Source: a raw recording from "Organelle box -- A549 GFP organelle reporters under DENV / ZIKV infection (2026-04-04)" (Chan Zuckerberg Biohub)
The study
Live A549 human lung adenocarcinoma cells, each well carrying one GFP-tagged organelle marker, were imaged in 3D every 6 h on a spinning-disk confocal, uninfected or infected with dengue or Zika virus, one well per condition for this marker.

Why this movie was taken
It is one field of many in a systematic collection, not chosen for what it shows. It comes from the dengue well D5 (9 fields filmed); control well D4 and Zika well D6 share the marker, layout and fixed contrast. Left panel: GFP-tagged PEX3, a peroxisome marker, as a maximum projection that may not span the cells' whole depth, reduced in size, gamma 0.7, brightest parts may saturate. Right panel: the same field in label-free phase, one plane, reconstructed from brightfield. Five frames at 0, 6, 12, 18 and 24 h after the first; filming began a few hours after virus was added, dose not given. Scale 0.352 µm per pixel. No channel reports which cells are infected. Cells can move, divide or detach unseen between frames. No bleaching, drift or focus correction was added. Fields of one well may overlap and are not independent replicates.

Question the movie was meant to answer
Do the number, brightness or distribution of PEX3-marked peroxisomes, or the cells' appearance in phase, change over 24 h in the dengue-exposed well, and if so when and in which cells?

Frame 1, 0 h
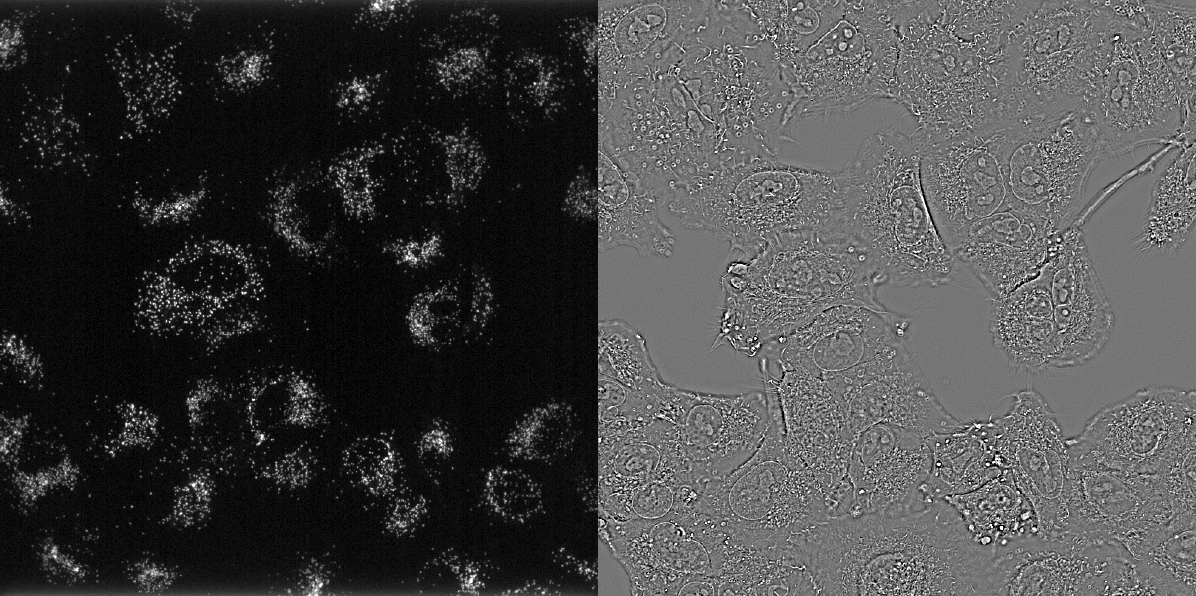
These A549 lung carcinoma cells each hold many peroxisomes, marked by GFP-tagged PEX3. This membrane protein docks PEX19, which delivers newly made membrane proteins to the organelle. Peroxisomes shorten very-long-chain fatty acids, begin ether-lipid synthesis, detoxify peroxide and carry some of the antiviral adaptor MAVS. They travel on microtubules, multiply by fission and are cleared by pexophagy. Dengue virus replicates on remodelled ER membranes. In other work, dengue and West Nile capsid bound PEX19, and infected cells lost peroxisomes and made less interferon. The series asks whether anything similar develops here over a day.

A few hours after virus was added, the peroxisome population looks intact. Most cells hold abundant separate PEX3 puncta, gathered beside or around the nucleus, often on one side and probably toward the microtubule-organising centre, with fewer reaching the thin cell margins. Density and brightness already differ between cells, so this baseline variation cannot be read as infection. Most cells are flat and well spread, with clear nuclear outlines and nucleoli, in a monolayer broken by cell-free gaps. A few are coarsely granular with strongly refractile edges, perhaps stressed, yet puncta persist where they lie. Nothing identifies which cells are infected.

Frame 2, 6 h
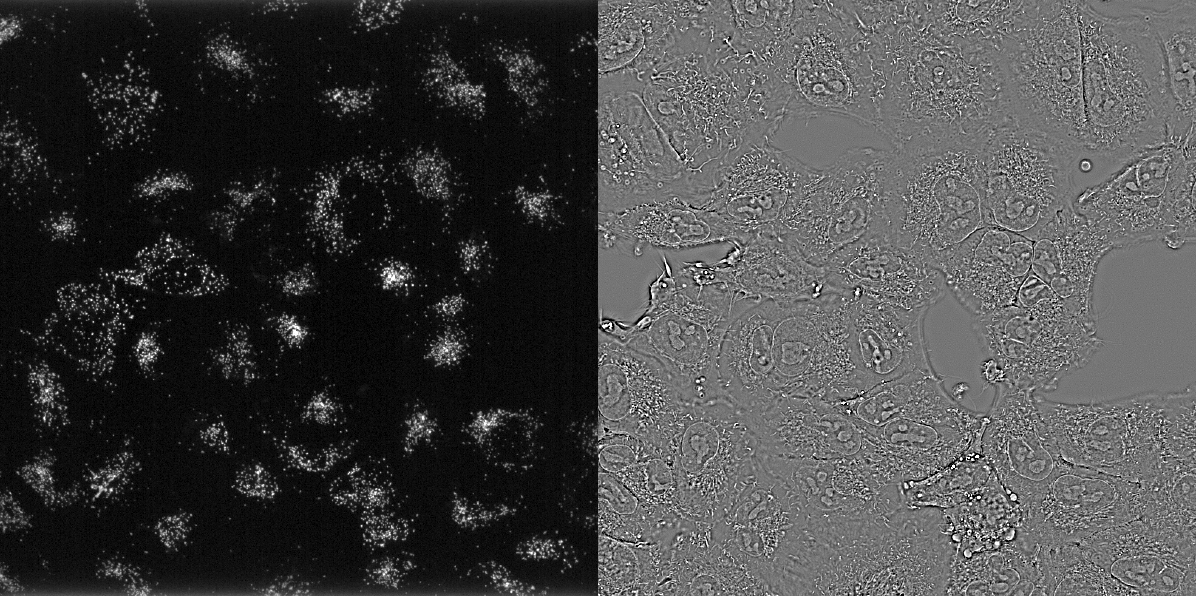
The peroxisome population persists but is redistributed. Most cells still hold many separate PEX3 puncta, yet more of them now pack these into a tight, bright cluster, often beside the nucleus, while a few keep broad rings or scattered puncta. Net dynein-driven transport toward the microtubule-organising centre would produce such clusters. So would cells becoming narrower as they crowd, and overlapping organelles in a projection look brighter without any gain in PEX3. Dengue could contribute, but the clusters are patchy and resemble those some cells already had at 0 h. There is no general peroxisome loss.

The monolayer meanwhile closes up: cells have moved into much of the open space and some gaps have shrunk, perhaps helped by unseen divisions. Neighbours have rearranged so much that few cells can be matched across six hours. Most look flat, with clear nuclei and nucleoli. The coarsely granular patch, probably the same cells, now carries larger rounded vesicles or blebs, suggesting worsening stress, though puncta remain in that area.

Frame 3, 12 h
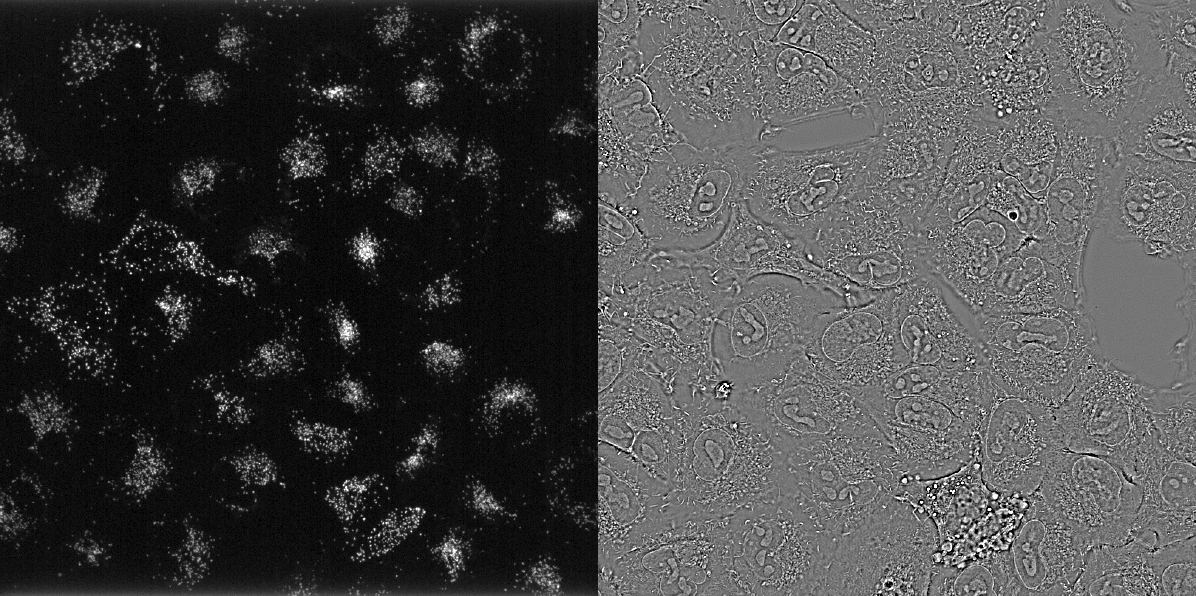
The peroxisome population is holding steady 12 h into filming: most cells still keep many separate PEX3 puncta beside the nucleus. The compaction noted at 6 h has not advanced; a typical peroxisome group still spreads about 7 µm from its centre, and tight bright clusters sit alongside looser groups and broadly scattered puncta. That mix argues against a uniform, progressive response to dengue, although changes in a minority of cells, or impaired peroxisome function, could go unseen.

Cell shape probably explains part of the variety. A spindle-like cell stretched between neighbours carries puncta along its narrow extension, as expected for organelles distributed on microtubules. Meanwhile cells have filled much of the remaining open space, leaving a slit where one gap was and a smaller large gap.

The stressed patch is now packed with refractile vesicles, consistent with worsening vacuolation or degeneration. It remains attached, and two well-separated groups of puncta lie inside it, so it is probably a pair of cells. Their peroxisomes are abundant and brighter than those of most neighbours, as they already were at 0 h, so they have not been lost. Infection is one possible cause of the vesicles; ordinary cell death is another.

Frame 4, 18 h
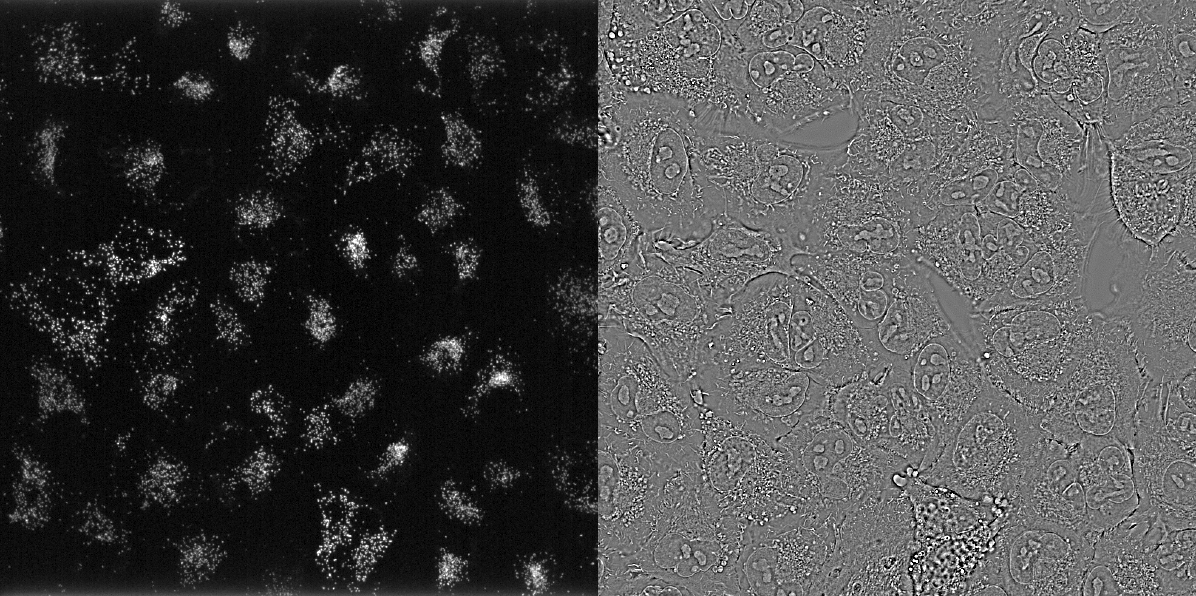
The peroxisome population is again maintained at 18 h, with no general loss or progressive clustering of PEX3 puncta. Some tight perinuclear clusters persist and others look looser, while neighbours keep broad scatters, so organelle positions seem to be shifting cell by cell, as microtubule transport and changing cell shape would allow. In the spindle-like cell, the puncta-filled extension has shortened and its peroxisomes now lie nearer the cell body, probably carried back with it.

Cells have spread further into the large gap, leaving a narrow remnant, so the monolayer can still migrate and possibly proliferate.

The stressed pair has narrowed, shifted to the lower border of the field and filled with rounded vacuoles, so its degeneration is advancing. Yet both groups of bright, well-separated puncta remain, perhaps in cytoplasm squeezed between vacuoles, which argues against wholesale peroxisome loss even in these damaged cells. Their puncta have even brightened while the rest of the field has not. More PEX3 per peroxisome could do this, but so could organelles stacked in thicker, contracting cells. Coarse vesicles are also conspicuous in a cell near another edge of the field. Neither can be attributed to dengue without an infection marker.

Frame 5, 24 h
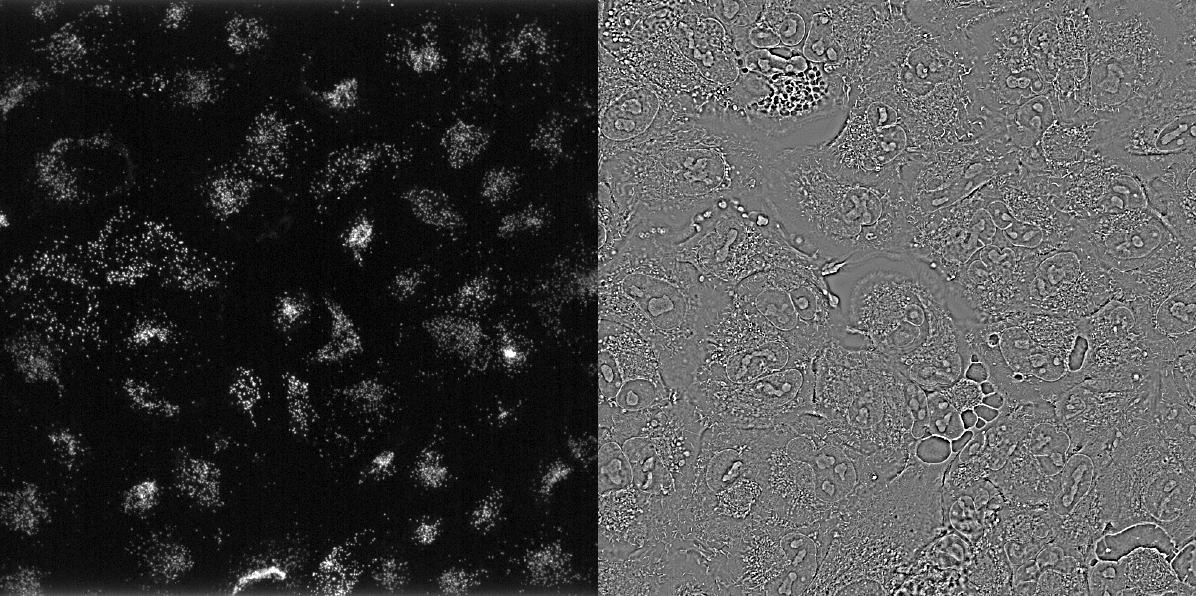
Large clear spaces now appear in or between more cells, while most cells keep their peroxisomes. One cell beside the upper gap is packed with small vacuoles, a chain of clear compartments up to about 11 µm wide borders a granular cell body, and one nearly 30 µm long curves around a cell near the lower edge. Swollen ER, endosomes or macropinosomes could produce these; the largest could instead be fluid pockets trapped between crowded cells. Zika causes ER-derived vacuolation in other work (PMC6971992), but similar clear compartments occur in an uninfected control field of this series, so they are no signature of dengue.

PEX3 puncta persist around all three sites, though dimmer and looser near the vacuole chain. The stressed pair has moved further across the lower border, so only part of its vacuolated cytoplasm remains in view. That part still carries bright, separate puncta, so there is no evidence that these cells detached or lost their peroxisomes. In a neighbouring cell, a saturated band of PEX3 signal arches over the nucleus with looser puncta around it. It is probably a dense perinuclear accumulation of peroxisomes, although a folded or overlying cell is possible.

One gap has closed and the central slit has widened around a rounded cell edge, so cells keep moving. Overall, 24 h brings scattered vacuolation without general peroxisome loss.

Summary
A549 cells distribute peroxisomes along microtubules and maintain their number through growth, fission and pexophagy; GFP-PEX3 marks their membranes. At 0 h most cells held many separate puncta, usually beside or around the nucleus. By 6 h groups were tighter, the typical spread falling from about 8 to 7 µm, but at 12, 18 and 24 h it stayed near 7 µm while compact and scattered arrangements coexisted. Transport, crowding and changing cell shape could all contribute. Most cells still carried abundant puncta at 24 h.

Meanwhile the cells migrated and filled nearly all the open space, gaps falling from about 16% of the field to under 2% by 18 h; at 24 h one gap had closed and a slit had widened. One patch, probably a pair of cells, was granular and refractile at 0 h, vesicle-filled by 12 h and coarsely vacuolated by 18 h, yet kept two groups of bright, separate puncta. By 24 h it had moved partly out of view, and the visible part was still vacuolated and rich in puncta. Large clear compartments or packed vacuoles had also appeared at three other sites, while most neighbours still looked flat and well attached.

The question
The movie answers this largely for the field as a whole. There is no general peroxisome loss: about 2,500 puncta were resolved in the field from 0 to 12 h and about 2,900 at 24 h, as more cells filled it. Puncta per group fell from about 57 to 43 between 0 and 6 h, when groups became smaller and more numerous and overlap could hide puncta, and then stayed level. Their typical brightness was steady to 18 h and slightly lower at 24 h. Group spread and puncta number at 24 h lie close to those in three uninfected fields, one of which also tightened over the day. Phase changes are clearer but local: one pair of cells deteriorates from 0 to 18 h without losing peroxisomes, and large vacuoles appear elsewhere at 24 h. Coarsely vesiculated or vacuolated texture covered about 2% of this field at 24 h, 1% of another dengue field, 2% of a Zika field and 0.1 to 0.6% of the three controls. Yet a control field at 6 h already had similar large clear compartments, and another a vesicle-filled, blebbing cell. With one well per condition and no infection marker, dengue cannot be shown to have caused any of this.

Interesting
1. Peroxisomes outlast early degeneration. Bright, well-separated puncta fill the vacuolated pair at 18 h and its visible part at 24 h, so decline does not begin with wholesale peroxisome loss. Their puncta brighten by about 30% from 0 to 18 h while others do not, through more PEX3 or thicker cells. I am confident of the overlap, less of the cause. Segmenting the 3D stack and adding death and viral-antigen stains would test this.

2. Large clear compartments form between sampled times. The 24 h chain and honeycomb-like cell were not evident at 18 h. They could be swollen ER, endosomes, macropinosomes or, for the largest, fluid trapped between cells; similar large spaces without virus make stress or crowding a serious alternative to infection. Imaging every 10 minutes with membrane, ER and endosome markers, dextran uptake and NS3 staining would distinguish these.

3. Peroxisome layout may be a lasting cell state. Bright scattered puncta recur in one group of neighbouring cells from 6 to 24 h, while a compact cluster recurs near the centre. This could reflect cell spreading or microtubule organisation. I am moderately sure of the pattern, but not that the cells are the same. Nuclear tracking and brief nocodazole treatment would test it.

